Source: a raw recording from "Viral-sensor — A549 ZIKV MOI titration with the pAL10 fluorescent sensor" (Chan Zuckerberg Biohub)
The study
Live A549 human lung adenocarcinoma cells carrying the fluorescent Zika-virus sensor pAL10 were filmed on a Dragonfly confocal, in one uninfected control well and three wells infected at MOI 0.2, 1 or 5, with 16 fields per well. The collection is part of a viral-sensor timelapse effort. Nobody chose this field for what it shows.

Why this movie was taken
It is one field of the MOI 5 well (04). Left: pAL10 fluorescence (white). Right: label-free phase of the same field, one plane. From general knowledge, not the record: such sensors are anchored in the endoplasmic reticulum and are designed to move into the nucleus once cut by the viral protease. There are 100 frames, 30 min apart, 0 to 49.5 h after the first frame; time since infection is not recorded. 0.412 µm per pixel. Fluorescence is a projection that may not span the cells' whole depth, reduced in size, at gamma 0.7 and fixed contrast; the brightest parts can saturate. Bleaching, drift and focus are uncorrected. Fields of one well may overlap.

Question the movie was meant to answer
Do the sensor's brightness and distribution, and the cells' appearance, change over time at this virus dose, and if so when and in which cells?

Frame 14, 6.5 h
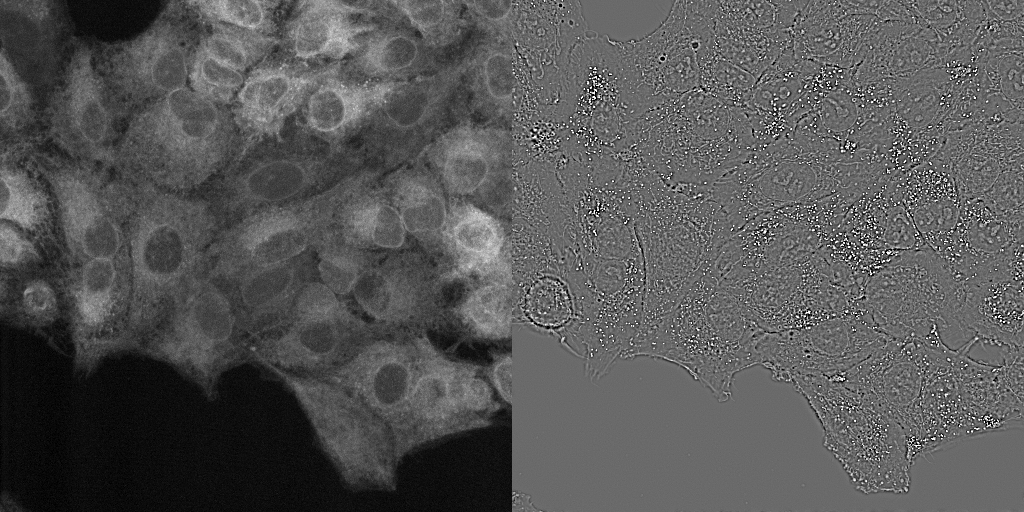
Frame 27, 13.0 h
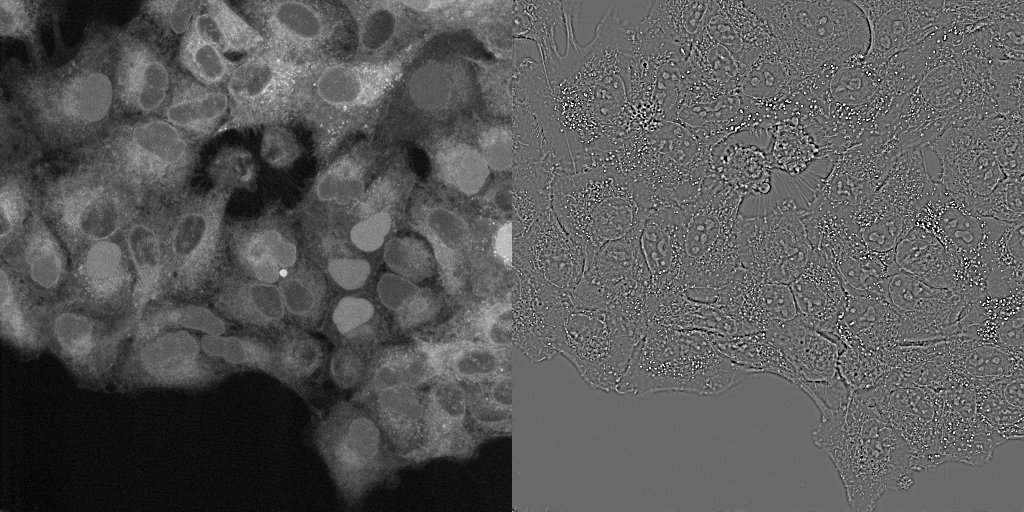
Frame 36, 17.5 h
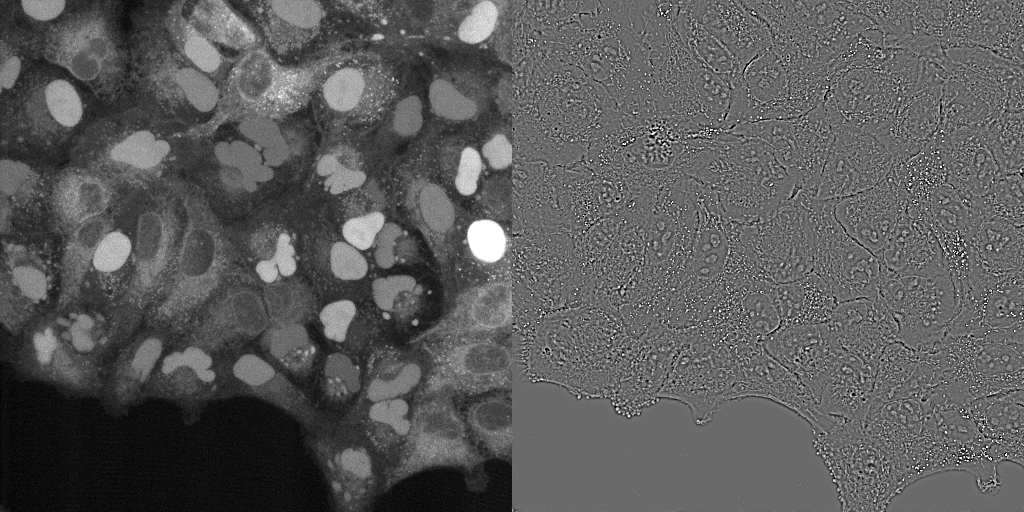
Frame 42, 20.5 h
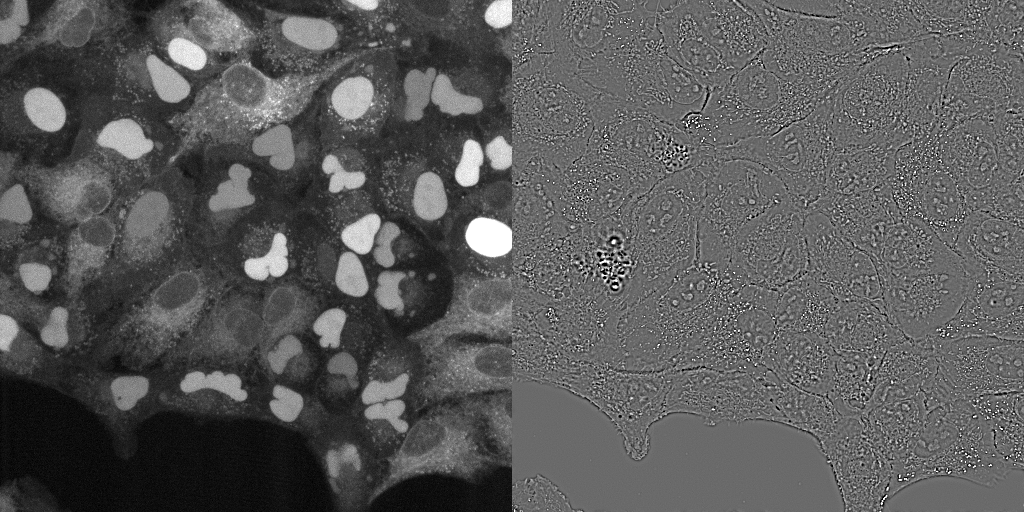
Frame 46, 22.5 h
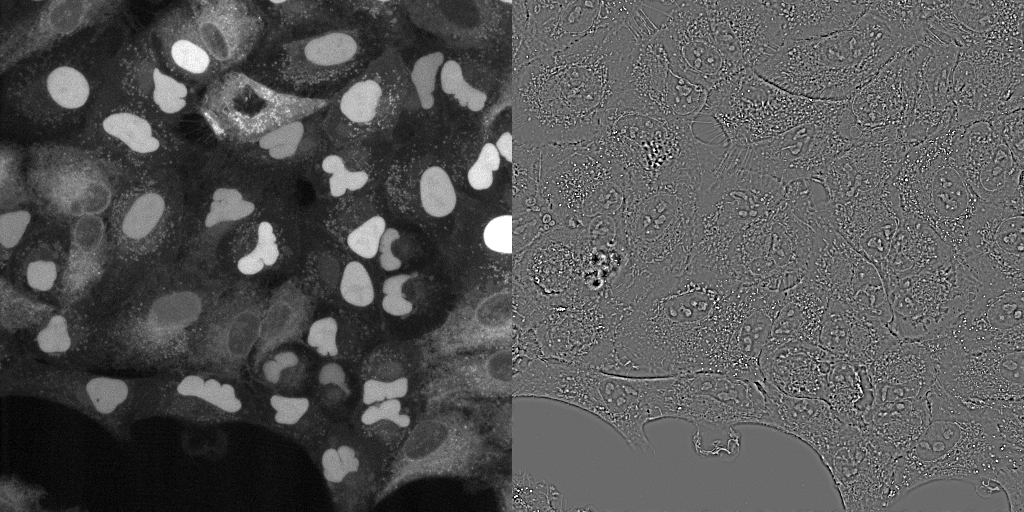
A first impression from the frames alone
Short-lived globules brighter than their own nucleus appear at the nuclear edge around the time of sensor release. Seen: at 12.5-14 h one spot beside a notched, still weakly filled nucleus is far brighter than that nucleus. At 15.5-17.5 h several cells show bright spots where the nucleus meets the granular juxtanuclear mass. By about 19.5-21 h the remaining globules are dimmer, closer to nuclear level, or gone. Inference: a simple nuclear bleb sharing one soluble pool should not outshine the nucleus. The globules could be chromatin-poor herniations or micronuclei that concentrate freed fragment, or local sensor aggregates or vesicles at the site of cleavage. If they reliably precede nuclear filling, they would be an early sign of protease activity that the nuclear ratio misses.

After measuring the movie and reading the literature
Bright sensor globules in some Zika-infected cells
In about one in five Zika-infected lung cells examined in two fields, bright blobs of a membrane-anchored sensor appeared for roughly three to six hours and then faded while the nucleus filled with sensor; what the blobs are was not tested.

The tests that would settle what these globules are (an uncleavable sensor, an ER, DNA or NS3 marker, an empty channel, raw stacks, faster frames) cannot be run on this record, and automated spot counts did not separate infected from uninfected fields. The by-eye result is narrower.

The globules themselves are real. In three measured cells they outshone their own nucleus: at least 4.3-fold falling to 1.15 in the lobed cell, 2.7 to 0.7 in the pair's lower cell, 3.8 to 1.0 in a third. The nucleus fills while the globule dims. Clear globules occurred in 6 of about 25 filled nuclei in this movie and 3 of about 19 in another field of the same well: a minority, read unblinded.

They are not a dependable early sign. They preceded visible filling in two of five cells timed and came after it had begun in three, and about 35 of 44 filling cells had none.

Their origin argues against nuclear blebs for most of them. In one cell they first appear in a distant process and later lie beside the juxtanuclear mass; in two more a swarm becomes a ring and vanishes. In the one cell measured, outer cytoplasm emptied from 18.4 to 4.7. ER clusters gathering at the nucleus would explain this; ER identity and cleavage as the cause of dimming are inference. Apparent swelling held for one globule only.

Against the reading: one uninfected cell carried a bright globule beside its nucleus for about 13 h, which favours aggregates. Recent division, seen in the three marked groups, is not sufficient, because three other dividing cells filled without globules.

The movie is a projection of unstated type. It could superimpose a body above or below the nucleus on its edge, so nuclear contact is not established, and it could make the outer cytoplasm look darker as cells change thickness. It is unlikely to create compact spots that persist for many frames beside cells without them, though it affects the exact ratios. Clipping makes one ratio a lower bound. The 30-min frames prevent identity tracking.

The record has no paper. The nearest opened work shows ER clusters arising at many sites and converging beside the nucleus in Zika-infected HeLa cells (PMC10754076). What remains new is only the timing with sensor release and the fading, in a minority of A549 cells from one well; an aggresome is the main rival (PMC13288479).

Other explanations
Misfolded-sensor aggregates carried to an aggresome: about 0.25. For: compact, bright, juxtanuclear; one lasting about 13 h in an uninfected cell; aggresome-like clustering of ZIKV vesicles reported in A549. Against: infected examples dim within about 3-6 h as the nucleus fills; but aggregates could also be cut or degraded.
Lysosome, autophagosome or ER-phagy bodies, or autofluorescence: about 0.1. Cannot be tested without a marker or empty channel.
Micronuclei or herniations as the main source: about 0.07. For: nuclear-edge position in A, lobed nuclei, nuclear-level brightness late on. Against: some arise far from the nucleus, many small ones per cell lie in the juxtanuclear mass, and they outshine nuclei before filling. No DNA dye.
Mitotic leftovers of clumped ER: about 0.03. A, B and C cells had divided about 2-5 h earlier, and mitotic cells show clumps, also uninfected. Against: A's patch is gone by f20-22, and main objects 5, 9 and 11 divided around f27-29 and filled without clear globules.
Artefact: unlikely as the main cause. Clipping affects few frames. Projection: see full report.

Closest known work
Nearest: PMC10754076 (passages read). Live ER marker in ZIKV-infected HeLa: ER clusters arise at several sites including peripheral ER, grow, merge, move to the nucleus and converge, about 16-28 hpi; NS proteins in clusters. Same: multisite origin and perinuclear convergence. Left as new: only the timing against sensor release and the loss of signal, in A549.
PMC13288479 (passages read): ZIKV/WNV in A549, aggresome-like one-sided clustering of replication vesicles and modified ER; main rival. Differs: no sensor globule phase in the passages read.
PMC9640912 (passages read): ER-anchored NLS-release reporter, DENV time-lapse; nuclear and perinuclear ER signals rise together; no globules in the passages read.
PMC5850402 (passages read): ZIKV ER-to-nucleus reporter in A549, filling from about 9.5 h; no globules in the passages returned.
PMC7708840 (passages read): dense crescent ER region in ZIKV cells by STED.
PMC8699624 (not opened; abstract): viroplasm organised with microtubules and MTOC.

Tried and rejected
Four automated spot or swarm detectors picked up ER speckle, cell edges and mitotic clumps. Control and infected totals overlap: a check gave 105, 130, 126 and 117 per million cell pixels in infected fields and 124 and 85 in controls; swarms in a check were 250, 310, 250 and 441 infected, 368 and 336 control. They neither support nor exclude the globules, since the detectors were not specific. One script returned no output. Rejected: globules as a reliable early sign (2 of 5 precede filling; about 35 of 44 filling cells show none). Rejected for most globules: nuclear bleb. Weakened: recent division as cause; general swelling.
Not possible here: uncleavable sensor, DNA, ER, NS3 or lysosome stain, empty channel, raw stacks, faster imaging.

